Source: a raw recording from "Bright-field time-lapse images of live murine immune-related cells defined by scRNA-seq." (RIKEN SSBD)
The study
The depositors filmed single live mouse cells in bright field, isolated each with an automated cell picker and profiled it by single-cell RNA sequencing, which gave its type. One set covers three cell lines (T cell, leukemia, hematopoietic progenitor), apparently imaged as a mixture (inferred from the file name); another covers primary blood mononuclear cells.

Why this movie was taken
It is one recording of many, made to pair label-free images of live cells with a sequencing-defined type; it was not chosen for any event and may be uneventful. This cell was assigned to the T cell line. No treatment, stimulus or control is recorded; medium, temperature and substrate are unknown. Greyscale transmitted light, 20x objective, one focal plane; brightness is optical contrast and depends on focus, not a reporter. 30 frames, 1 min apart, 0 to 29 min. The field is a 32 x 32 µm crop, enlarged 4x to 0.08 µm per pixel, with fixed contrast and no frames dropped or averaged. The crop appears re-centred on the cell in each frame (inferred), so travel across the dish cannot be read.

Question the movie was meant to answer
What do the shape, outline and internal texture of a single live T-line cell look like over 29 min, and do they change?

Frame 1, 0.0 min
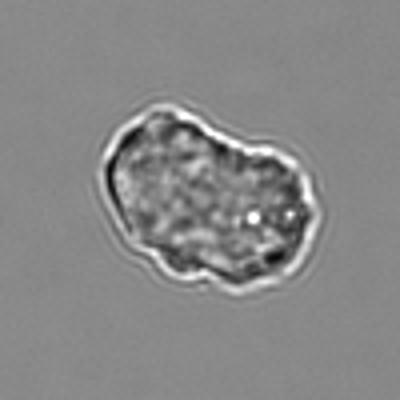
This is a single living mouse T-line cell, a lymphocyte whose shape is set by a thin actomyosin cortex under its membrane. In other T cells, Arp2/3-driven actin growth pushes the front outward while myosin II contracts the sides and rear. The nucleus fills most of the cell, and the centrosome, mitochondria and lysosomes crowd into the remaining cytoplasm, often behind the nucleus in a migrating cell. With no label or stimulus, the recording asks how much of this activity shows in outline and texture alone over 29 min.

The cell starts out intact and not at rest. It is about 17 by 12 µm, large enough for a growing, cycling line rather than a small resting lymphocyte, and its sharp, continuous edge suggests an unbroken membrane. A relaxed suspended cell would round up under cortical tension; this one is elongated, with shallow indentations on both long sides and small bulges, so its cortex is probably pulling and yielding unevenly. Two highly refractile granules, perhaps lipid droplets or lysosomes, lie toward one end, hinting at front–rear polarity. The nuclear border cannot be resolved. The waist could also be an early cleavage furrow, but the texture runs through it uninterrupted; later frames should decide.

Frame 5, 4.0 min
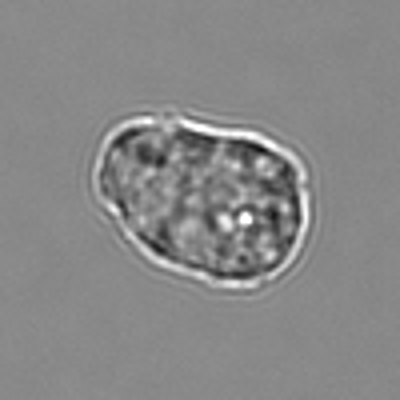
The cell is reshaping its cortex minute by minute without committing to a lasting front or to division. The waist tightens into a distinct notch at 1 min, giving two lobes, then shallows, and by 4 min only a gentle concavity remains on one flank. A cleavage furrow would normally keep ingressing, so this reversal makes early cytokinesis unlikely. A local myosin II contraction that then relaxes is more plausible, though a rolling cell could also alter the profile.

The granule-bearing end forms an angular bulge at 3 min that is gone by 4 min, leaving a smoothly rounded end. That lifetime fits a small bleb or a brief actin-driven protrusion; bright field cannot tell which. The brightest granule stays in this half throughout, while its neighbours shift or leave focus, suggesting organelles jostling within a persistently organelle-rich region. This keeps polarity possible, but the cell sustains no leading edge. Overall size barely changes and the cell shows no swelling or collapse, so it still appears viable.

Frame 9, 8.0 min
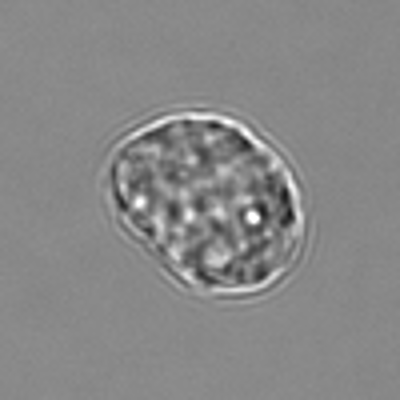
The cell draws in its granule-poor lobe and rounds up, so the cortex is probably evening out its tension rather than building a front. A shoulder sets this lobe off at 5 min; by 6 min it has shortened to a small cap behind a notch, by 7 min, when the cell is roundest, only an angular corner remains, and by 8 min the cell is a nearly smooth oval of about 16 by 13 µm. Myosin II pulling back a protrusion would fit, as would the cell rolling to show a shorter profile. The projected outline loses roughly a tenth of its area over these four minutes and the rim weakens at 7–8 min, so the cell has probably grown taller or tilted rather than lost volume.

The brightest granule stays in its original half, but a second bright spot lies toward the opposite flank at 7 min and near the opposite end at 8 min. It may have been carried there at about 2–3 µm per minute or come into focus, since one-minute sampling cannot identify it. This weakens the earlier idea of a granule-rich pole. The notch again disappears without dividing the cell, arguing further against cytokinesis.

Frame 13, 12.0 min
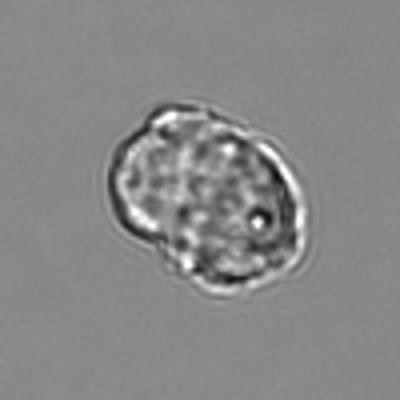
The cell breaks its brief rounding and pushes out a broad lobe on the side away from its brightest granule, the same side from which it drew in a lobe at 5–8 min, so the evened-out cortex at 8 min was only a pause. The border there turns irregular at 9 min, and by 10 min a smooth, rounded lobe with fine, granule-poor texture stands behind a notch on one flank. Granules show in it at 11 min, as the cell lengthens by about 1 µm. By 12 min the length is almost unchanged, and a small second bulge has risen on the lobe's shoulder.

Pressure pushing out a weak stretch of cortex would give this smooth front, with organelles following later, but an ordinary bleb is a poor match: in Arp3-depleted cytotoxic T cells, blebs average about 3 µm across, expand in about 19 s and retract in about 32 s (PMC7028084), whereas this lobe is about 10 µm wide and lasts at least two minutes. Broad actin-driven spreading is also possible, or the nucleus shifting into that end. The lobe's reversed edge contrast suggests it sits at another height, so tilting or rolling may contribute.

The notch lasts from 10 to 12 min, longer than before, but stays one-sided and shallow, unlike a cleavage furrow. With the brightest granule still opposite the lobe, weak polarity again looks plausible.

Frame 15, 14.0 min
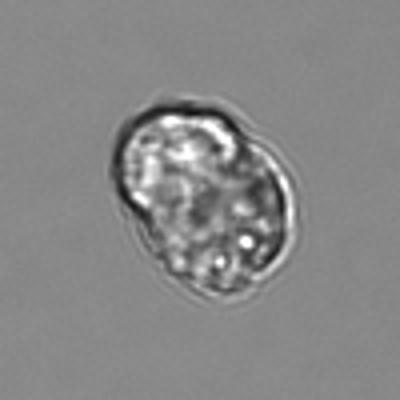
The cell merges its small shoulder bulge into the growing lobe, forming one broad, rounded front with a narrower waist behind it. By 13 min the bulge is no longer separate: the lobe fills one end and indentations mark both flanks. By 14 min one flank has relaxed to a shallow concavity, while the other keeps its notch. The cortex was probably weak or pushed outward by actin across this whole end, while myosin II tightened behind it. Migrating lymphocytes can form such constrictions, but no travel can be read here.

The two-sided waist at 13 min qualifies my one-sided argument against cytokinesis, yet its partial relaxation and the continuous texture across it still favour reshaping.

The brightest granule stays opposite the lobe, and a second appears near it by 14 min, carried there or brought into focus. Weak polarity therefore gains support. The lobe's rim fades and then darkens, so height or tilt is also changing, and its altered texture need not mean organelle entry.

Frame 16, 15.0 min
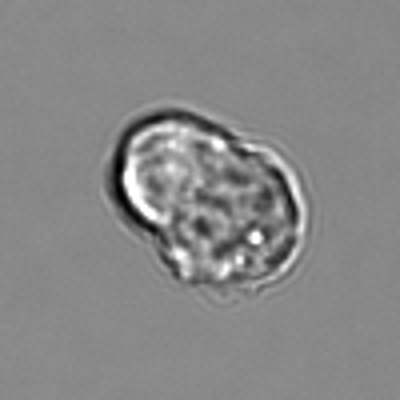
The cell keeps its broad lobe but shifts it toward one flank. The shoulder beside one notch flattens into a straight slope, while the opposite side of the lobe fills out and the notch below it becomes clearer. The cortex is probably relaxing or pulling back on one side and yielding to pressure, or being pushed by actin, on the other. Rolling could produce part of this, since the whole long axis also turns slightly.

Inside the lobe, the coarse bright patches of 14 min give way to finer, more even texture behind a smooth rim. This could be cytoplasm or nucleus filling it, or a changed focal height. The two refractile granules remain together opposite the lobe, so weak polarity persists. The granule-bearing end flattens, with a faint contour just outside it that may be a thin out-of-focus membrane fold or only an optical fringe. The waist has not deepened overall, which again argues against cytokinesis.

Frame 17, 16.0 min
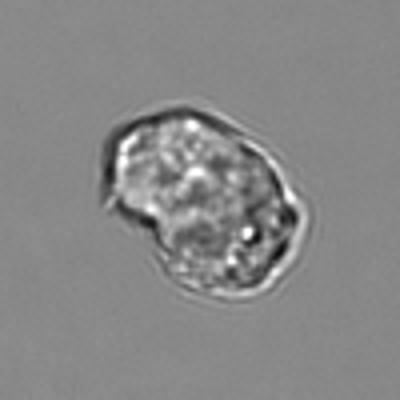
The cell now contracts unevenly, and its smooth lobe becomes angular as the waist turns one-sided. The notch on one flank sharpens into a step, while the opposite indentation fills out to a nearly straight edge. This fits myosin II tightening one side as the other relaxes, though rolling could also hide a notch. Losing half the waist again argues against a cleavage furrow.

The lobe's rim breaks into flatter facets, with a tiny spike at the corner beside the notch, perhaps a short actin-based protrusion or a membrane fold seen edge-on. Its even texture turns coarser, so the smoothness at 15 min was probably transient or focus-dependent.

The granule-bearing end, flat a minute ago, rounds outward and gains a blunt corner on one side. The faint contour outside it may therefore have been a thin bulge that cytoplasm has since filled, but refocusing could look similar. The two granules remain together there, so polarity persists internally while both ends remodel, without one clear leading edge.

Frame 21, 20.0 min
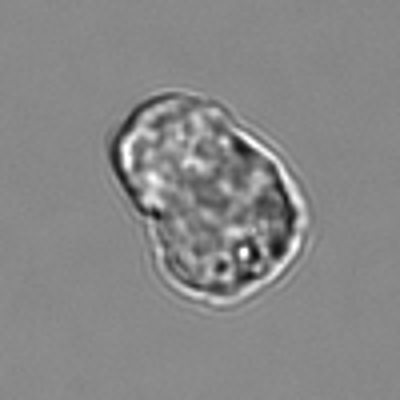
The cell relaxes its waist, then tightens it again, repeating the sequence of 12–14 min rather than progressing. By 17 min the step has flattened into an almost straight flank, and the lobe ends in a pointed corner, perhaps the earlier spike shifted or a new fold. At 18 min that corner gives way to a low, faint-rimmed bulge, and by 19 min the whole end is a smooth, rounded lobe with indentations on both flanks. By 20 min one indentation has softened while the other stays a sharp notch.

Cortical tension probably drops and rebuilds around the lobe's base, letting pressure or actin growth round the lobe outward; the changing rim means tilt may contribute. A second partial relaxation is hard to reconcile with a cleavage furrow.

The brightest granule remains opposite the lobe. Its neighbour's place is now taken by a dark spot, possibly the same granule at another focal height, so earlier appearances of a "second" granule may partly reflect focus. Internal polarity outlasts these shape changes.

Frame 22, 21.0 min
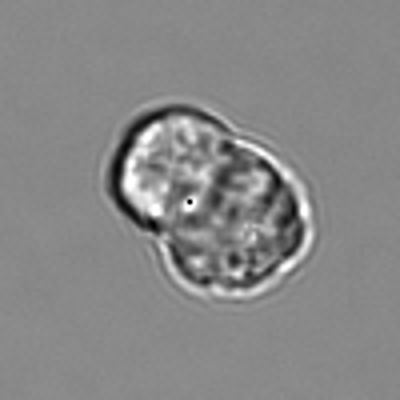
The cell rounds its lobe further and pinches both flanks again, so the partial relaxation at 20 min was brief. The softened indentation returns, opposite the notch that persisted, and the lobe becomes a nearly circular cap while the rest of the cell rounds up too. Myosin II tension around the lobe's base, with pressure rounding the weaker cortex beyond it, would fit. The lobe's rim is now thick and dark while the body's stays bright, so the two parts probably sit at different heights, and tilting could exaggerate the waist. Texture still crosses it, and one more pinch does not show cytokinesis.

The brightest granule is no longer visible opposite the lobe, and a very bright one appears at the lobe's base, about 6 µm away. Motor transport or cytoplasmic flow could cover that in a minute, but rolling or refocusing could equally hide one granule and reveal another. The dark spot stays near its old place. My claim that internal polarity outlasts the shape changes was therefore too strong.

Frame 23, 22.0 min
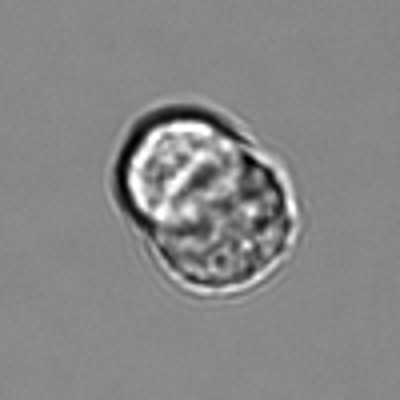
The cell becomes more compact and its waist opens again: both notches shallow to slight angles, and the outline shortens by just over 1 µm while its width barely changes. Relaxing tension at the lobe's base, with the cortex drawing in along the long axis, would fit. But losing nearly a tenth of the projected area within a minute, without widening, more likely means that the cell has also tilted or thickened in height than that it has lost volume. The lobe's still stronger dark rim supports that. The pinch has now reversed once more, so cytokinesis remains unsupported.

Inside the lobe, a straight bright band about 4 µm long appears beside a dark one, parallel to the waist. It may be a fold in the membrane or nuclear envelope brought into focus; one frame cannot identify it.

The very bright granule is gone from the lobe's base, leaving only a dimmer spot nearby, while a small bright granule shows again in the granular body, within about 1 µm of where the brightest one lay at 20 min, and the dark spot persists beside it. This favours refocusing over transport for last minute's apparent 6 µm jump.

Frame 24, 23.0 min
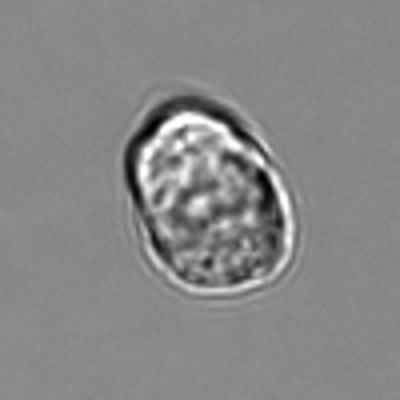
The cell erases its waist and starts a narrower bulge at the tip of the old lobe. Both flanks now run almost straight into the granular body, making the cell egg-shaped, while a shallow new indentation sets the bulge apart from one shoulder. Tension at the lobe's base has probably fallen, with pressure or actin growth pushing out a smaller patch of cortex. The bulge's outer rim is thick and blurred, so it probably lies at another height, and the long axis has turned slightly; some tilting or rolling is therefore likely. With the former waist nearly gone, a cleavage furrow is now very unlikely.

The straight bright band has disappeared, leaving patchy texture and only a short pair of bright and dark streaks near one flank. It was therefore a brief fold or a focus-dependent view, not a stable structure. The dark spot stays in the granular body, suggesting that this region has not rolled far, so real cortical reshaping probably contributes too.

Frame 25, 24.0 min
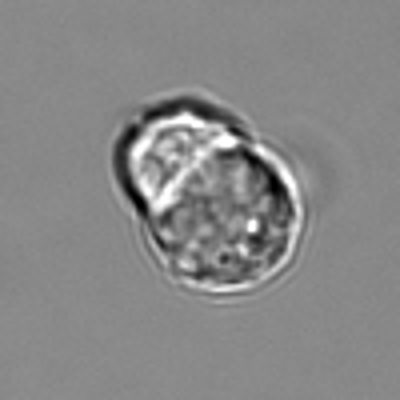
The cell is now divided in appearance into a lobe and a rounder granular body, with a straight bright boundary running about 8 µm from flank to flank, where texture was continuous a minute ago. A notch has returned on one side and a weaker angle on the other. The line meets the lobe's bright inner rim at both flanks, so together they outline the lobe almost completely. A tight constriction could fold the membrane here, or the lobe could lie partly over the body so that its own lower edge is seen. The nuclear edge is also possible. Cortex left behind at a bleb's base is known as an F-actin scar, seen with a fluorescent reporter in Dictyostelium (PMC5532237); whether bright field would show one is doubtful.

A contact between two cells, either a late division or an attached neighbour, must be reconsidered, because texture no longer visibly crosses the waist. Unequal parts and repeated reopening argue against ordinary cytokinesis without excluding it. My "very unlikely" at 23 min was too strong, as was dismissing the shorter band at 22 min, which lay at nearly the same level and angle.

The lobe keeps its dark rim, so it probably still sits at another height. A bright granule reappears in the body near the persistent dark spot, probably through refocusing, restoring some support for polarity.

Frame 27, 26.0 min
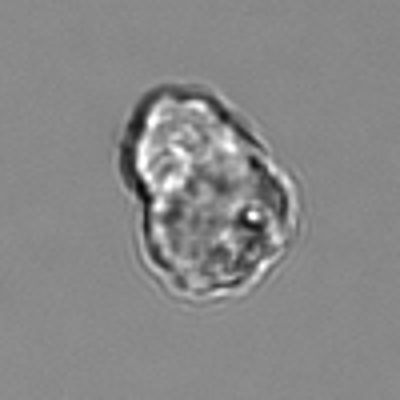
The cell loses the boundary across its waist in two minutes, which argues against a wall between two cells and favours a transient fold or an overlapping lobe edge. By 25 min only bright patches remain near the flanks, and by 26 min texture runs from the granular body into the lobe. A cortical remnant at the lobe's base is also possible: in Dictyostelium the cortex left behind by a bleb is degraded while a new one forms under the bulged membrane (PMC5532237). The lobe's dark rim also thins by 26 min, however, so a change in height could have taken the line out of focus. An attached neighbour or late division is now less likely, though not excluded.

The cell lengthens slightly and narrows toward the lobe, keeping a clear notch on one flank and a small step on the other. Its granular end turns angular at 25 min, then shallowly scalloped, probably through patchy cortical contraction or small blebs. The bright granule stays in this half for all three minutes, modestly supporting internal polarity, while the dark spot is no longer distinct.

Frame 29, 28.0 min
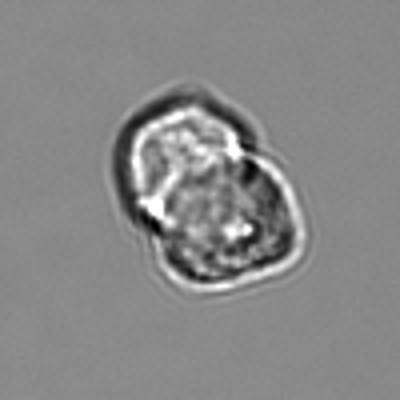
The cell rebuilds the boundary across its waist, then partly loses it again, while the lobe remains distinct. At 27 min a kinked bright line about 7 µm long joins the flanks, and the body beneath it presents a rounded, fairly even area to the lobe. That area could be the nucleus pressing into the waist, or cytoplasm behind a cortical fold or remnant. By 28 min the line survives clearly only near one flank, with bright wedges at both notches, probably where membrane folds inward under renewed myosin II tension.

The line returned as the lobe's dark rim thickened, so its loss at 26 min may have been a focus change; that loss was weaker evidence against two attached cells than I claimed. Its break-up under a still-thick rim nevertheless favours a changing fold over a complete wall.

The granular end smooths its scallops into a continuous, flatter edge, suggesting more even tension. Its bright granule stays there and gains a close neighbour at 28 min, so internal polarity holds.

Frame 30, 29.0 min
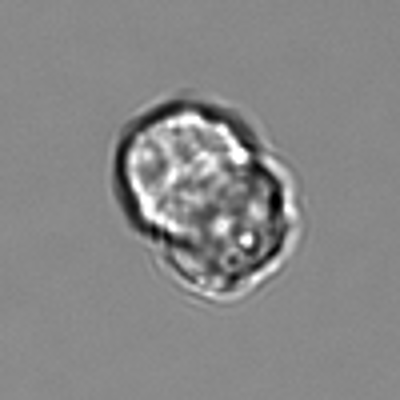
The cell opens its waist on one flank and shortens by about 1 µm as the granular half narrows slightly. On that flank the bright wedge stretches into a band along the lobe's edge and the lobe's dark rim reaches further toward the granular end, so the lobe takes up more of the outline, while the opposite notch only softens. The lobe's outer width does not measurably grow. Falling tension on that side of the base, letting cytoplasm or nucleus move forward, would fit; but tilting could shift the apparent border between the halves just as well, so a transfer of bulk is not shown.

The line across the waist is reduced to short streaks while the lobe's rim stays thick and dark, which favours a changing fold or overlap over a complete wall between cells. The granular end turns angular again, so its smoothness at 28 min was brief. Its two granules now lie about 2 µm apart, with a ringed dark spot nearby, through movement or refocusing.

Over 29 min the cell repeatedly remodels without visible separation or collapse. Internal polarity recurs, but neither migration nor a fixed cell-type signature can be read from this recording.

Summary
A lymphocyte's shape reflects internal pressure and actin growth pushing against a thin cortex that myosin II pulls inward. This T-line cell kept changing that balance, probably locally, while staying intact. It began elongated with shallow indentations (0 min), briefly notched at 1 min, then drew in its granule-poor lobe, was roundest at 7 min and a smooth oval at 8 min. From 10 min a broad lobe grew at that same end, opposite the brightest granule, with a waist on both flanks at 13 min. The waist relaxed and tightened repeatedly: nearly straight flanks at 17 min, pinched at 19 and 21 min, almost gone at 23 min. A short band appeared there at 22 min; a straight line crossed the waist at 24 min, faded by 26 min, returned kinked at 27 min and broke into streaks by 29 min. Slow outward yielding at one end with contraction around its base fits, but ordinary blebs do not: in Arp3-depleted T cells they are about 3 µm wide and last under a minute (PMC7028084). The lobe's changing rim means height, tilt or rolling contributed. No separation, collapse or lasting leading edge appeared.

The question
The movie answers this partly. The outline clearly changes: elongated at 0 min, oval at 8 min, lobed at 14 min, notched at 20 min, bipartite at 24 min and broad-lobed at 29 min. Length mostly stays near 16–18 µm and width near 12–14 µm; projected area drifts by about a tenth either way, without obvious swelling. The texture is coarse and patchy, with one or two refractile granules usually in the half opposite the lobe after 10 min. It also changes, but the lobe's rim turns from bright to dark, so focus and real reorganisation cannot be separated. A single plane, one-minute sampling and re-centring hide volume, granule paths and migration. In three other T-line recordings the cells stayed rounder (length about 1.1 times width, against 1.4 here) and showed no lasting waist, while one leukemia-line cell kept a protruding bulge. This lobed shape is therefore not a T-line signature.

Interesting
1. The waist reopens and re-forms near the same end (13–29 min). This could be pulsed myosin II contraction at a persistent weak region; in zebrafish progenitors, uneven cortical tension acts as a constricting belt that makes stable-bleb cells pear-shaped (PMC4328143). I am fairly sure of the shape changes and unsure of the cause. Image myosin light chain and F-actin every few seconds, in three dimensions, with and without blebbistatin.

2. A line crosses the waist at 24 and 27 min. It could be a membrane fold, the edge of a lobe lying partly over the body, a cortical remnant, the nuclear edge or contact between two attached cells; two cells matter because they would mix the sequenced RNA. The whole outline covers about the same area as single cells in two other T-line recordings and less than in a third, which argues against two full-sized cells but not against two small daughters. I lean modestly toward a fold or overlap, because the line breaks up at 28–29 min while the rim stays dark. Confocal membrane and DNA dyes would decide, and doublet checks on the sequencing data would help.

3. Bright granules recur opposite the lobe, suggesting a weak internal axis that survives remodelling. Confidence is low to moderate: the brightest one disappeared there at 21 min, only a small one showed at 22 min and none at 23 min, before a bright one returned at 24 min, so focus affects identity. Track lysosome, lipid and centrosome labels in z-stacks, then test microtubule disruption.

